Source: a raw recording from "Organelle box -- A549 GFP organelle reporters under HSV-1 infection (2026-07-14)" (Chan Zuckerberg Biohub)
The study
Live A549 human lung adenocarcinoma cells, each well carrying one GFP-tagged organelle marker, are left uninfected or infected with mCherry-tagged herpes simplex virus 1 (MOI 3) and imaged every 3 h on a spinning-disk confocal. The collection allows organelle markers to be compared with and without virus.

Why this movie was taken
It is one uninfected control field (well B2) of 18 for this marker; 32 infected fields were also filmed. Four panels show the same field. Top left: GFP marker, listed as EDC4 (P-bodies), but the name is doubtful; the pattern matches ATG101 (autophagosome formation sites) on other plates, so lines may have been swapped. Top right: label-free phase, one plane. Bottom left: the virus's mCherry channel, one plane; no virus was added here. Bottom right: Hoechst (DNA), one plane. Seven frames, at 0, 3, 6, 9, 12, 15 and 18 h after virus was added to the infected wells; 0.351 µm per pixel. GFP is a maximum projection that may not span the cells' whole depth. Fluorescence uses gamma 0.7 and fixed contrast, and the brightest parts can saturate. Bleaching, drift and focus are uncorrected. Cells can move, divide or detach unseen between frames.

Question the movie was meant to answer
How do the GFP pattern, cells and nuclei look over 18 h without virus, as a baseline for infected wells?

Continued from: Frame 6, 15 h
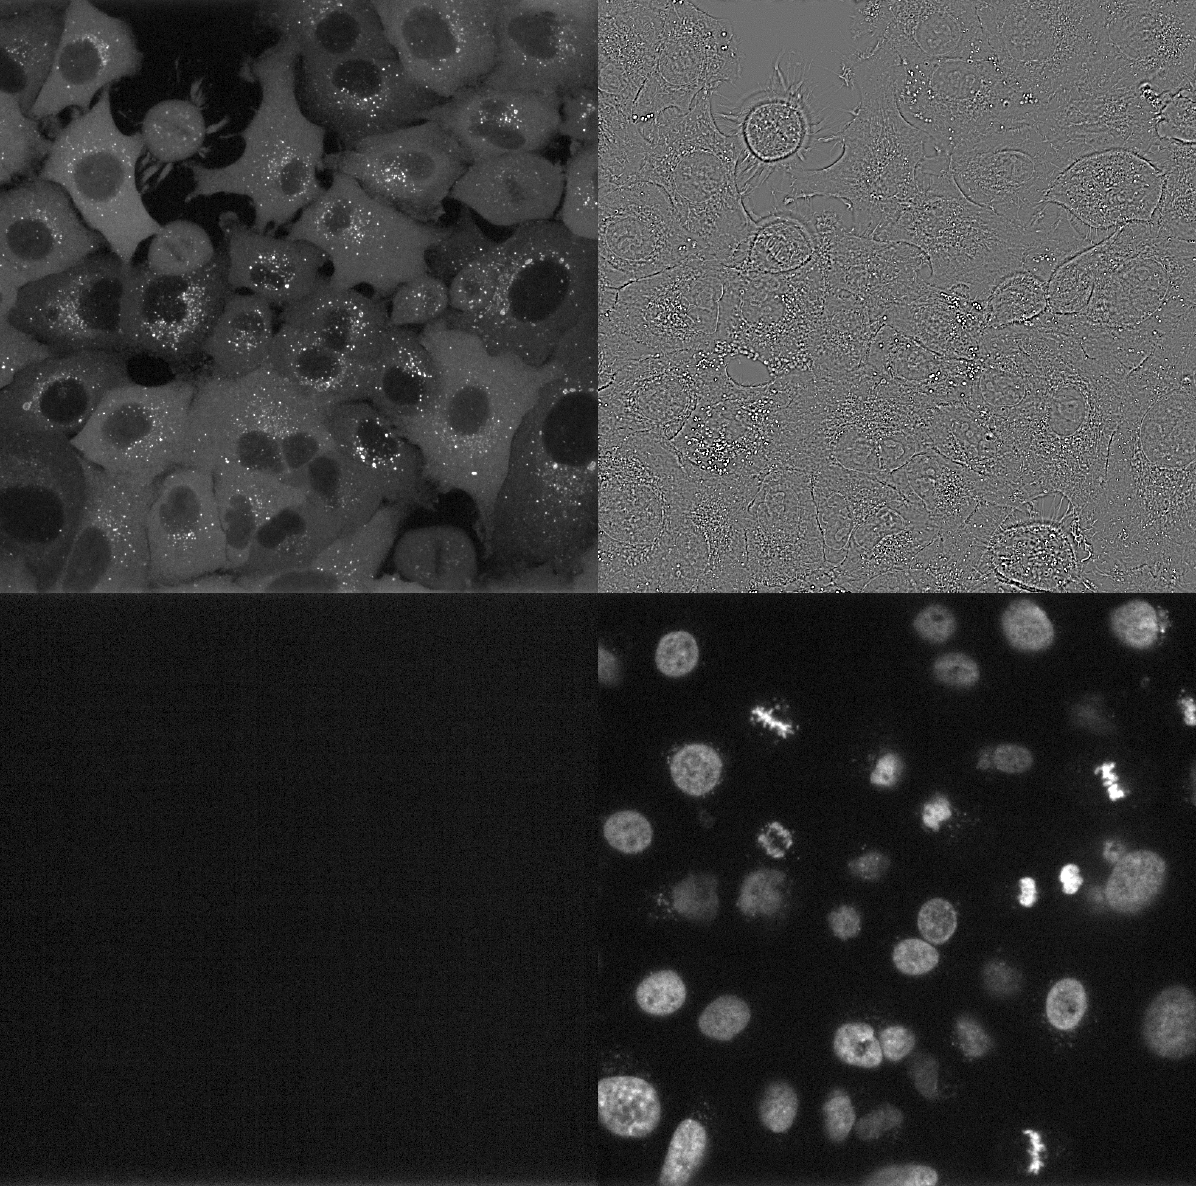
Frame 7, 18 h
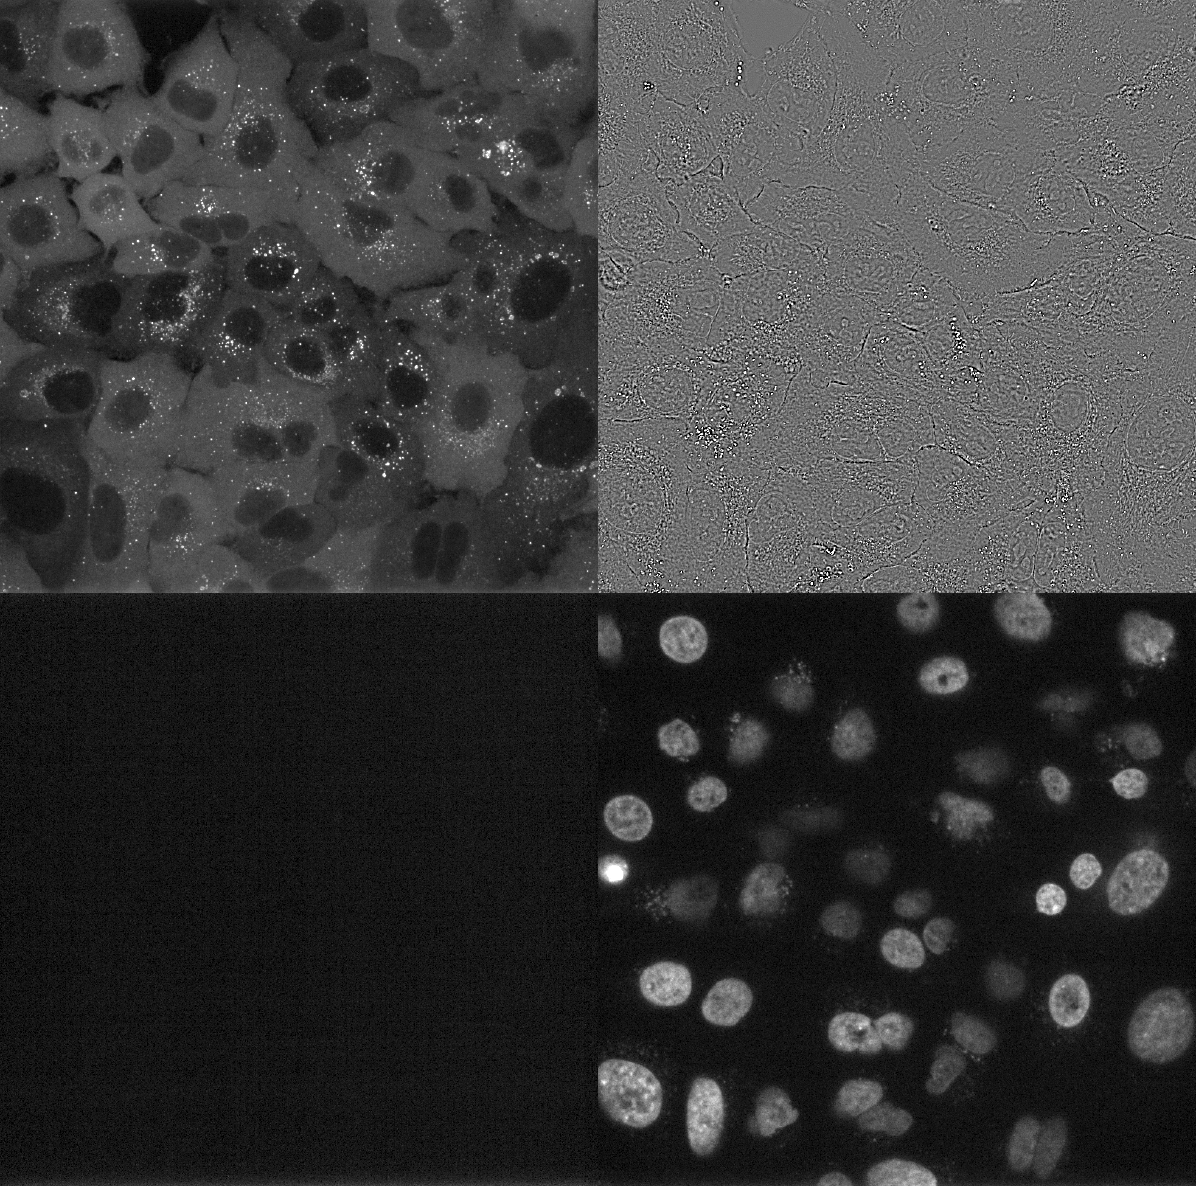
The burst of mitosis has ended: its cells have returned to interphase, and no clear mitotic figure remains. The right-hand metaphase cell has become two cells with nuclei on either side of its old plate, while the telophase pair now has small, round, decondensed nuclei. The upper metaphase and prometaphase cells have also been replaced by spread cells. The bright cell beside them has probably divided unseen into two small, equally bright ones. The lower-right metaphase left two parallel nuclei with no obvious boundary between them, so cytokinesis may be incomplete or have failed.

Of the two central neighbours, one has been replaced by two smaller nuclei while the other persists in interphase. Nuclei sharing cytoplasm usually enter mitosis together, so this independent timing fits separate cells.

Respreading and division have sealed the smooth-edged hole and nearly filled the upper open ground, leaving about 2% of the field bare against about 8% at 15 h. Perinuclear puncta persist. A saturated, compact DNA body in a small rounded cell at the left edge is probably pyknotic, while the earlier dying bodies have almost faded from this plane. mCherry remains absent: without virus, the baseline is proliferation with sparse death.

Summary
These uninfected A549 cells grow, migrate and divide while keeping their tagged protein split between a diffuse cytosolic pool and mostly perinuclear puncta. At 0 h they form a subconfluent sheet, with about 32% of the field bare. From 3 to 9 h, cells reshape and spread into the gaps, probably through actin protrusion and myosin contraction, cutting bare ground to about 8%. Daughter pairs at 6 and 9 h imply divisions missed between frames, and the 9 h pair is still joined by a midbody. A metaphase cell is caught at 12 h. At 15 h six cells are in mitosis and the large flat cell has become two. By 18 h these have returned to interphase and most have respread, leaving about 2% bare, with nuclei up from about 26 to nearly 50, partly through cells entering the field. Bright puncta thin out in cells before anaphase and are present again in a telophase pair and beside daughter nuclei. Death stays sparse: two condensed or fragmented DNA bodies near the right-hand cells early, fading by 18 h, and one compact, probably pyknotic body at 18 h. The mCherry channel stays at background, while it rises clearly in an infected field shown at the same contrast.

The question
The movie answers this partly. Without virus, GFP puncta persist for 18 h with strong cell-to-cell variation. Bright puncta per cell area stay nearly level after 6 h. Median cytosolic GFP falls by about 16%, mostly by 9 h, but not in another field of the same well, so no general trend is shown. Cells spread and proliferate (6 to 18 h, especially 15 h), while interphase nuclei keep textured chromatin and dark, probably nucleolar areas. The baseline is not static: density rises, and mitosis alone rounds cells, condenses DNA and reduces puncta, so infected wells should be compared at matched times and cell-cycle stages. The 15 h burst is not seen in two other control fields, so mitotic timing should be pooled across fields. This field is sampled every 3 h, with uncorrected focus and bleaching, so small intensity changes are unreliable. It cannot settle whether the tag is EDC4 or ATG101, or show any effect of infection.

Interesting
1. Four cells in prometaphase or metaphase at 15 h hold about 1 to 8 bright puncta, against 6 to 31 at 12 h, yet a telophase pair holds as many as before. Puncta may dissolve and reform, or disperse below detection. I am fairly confident of the reduction but not its mechanism. P-bodies disperse in mitosis [PMC3534667] and ATG13 puncta are repressed [PMC7138195], so loss alone does not discriminate. Most interphase cells counted carry more puncta than the 4 to 7 P-bodies reported in U2OS cells [PMC3534667], which leans against EDC4. Imaging full volumes every few minutes, with DCP1A and an autophagosome marker such as WIPI2, would test this.

2. Two unequal, touching nuclei in the lower group share one puncta cluster from 0 to 18 h without visible mitosis, and a 15 h metaphase elsewhere leaves paired nuclei at 18 h. The first could be a non-cycling binucleate cell, but a phase line lies between its nuclei from 9 h, so two closely pressed cells are also possible. The second could be failed or delayed cytokinesis. Confidence is low; membrane labelling, longer tracking and a cell-cycle reporter would test it.

3. Puncta vary widely between cells but do not follow cytosolic brightness: around nuclei their density shows no significant correlation with it at any time in this field, and only a weak positive one at some times in two other control fields. Puncta formation may therefore not simply follow expression level. Projection depth and cell shape could mislead, so confidence is low. Per-cell segmentation of three-dimensional stacks, with total protein measured, would test it.

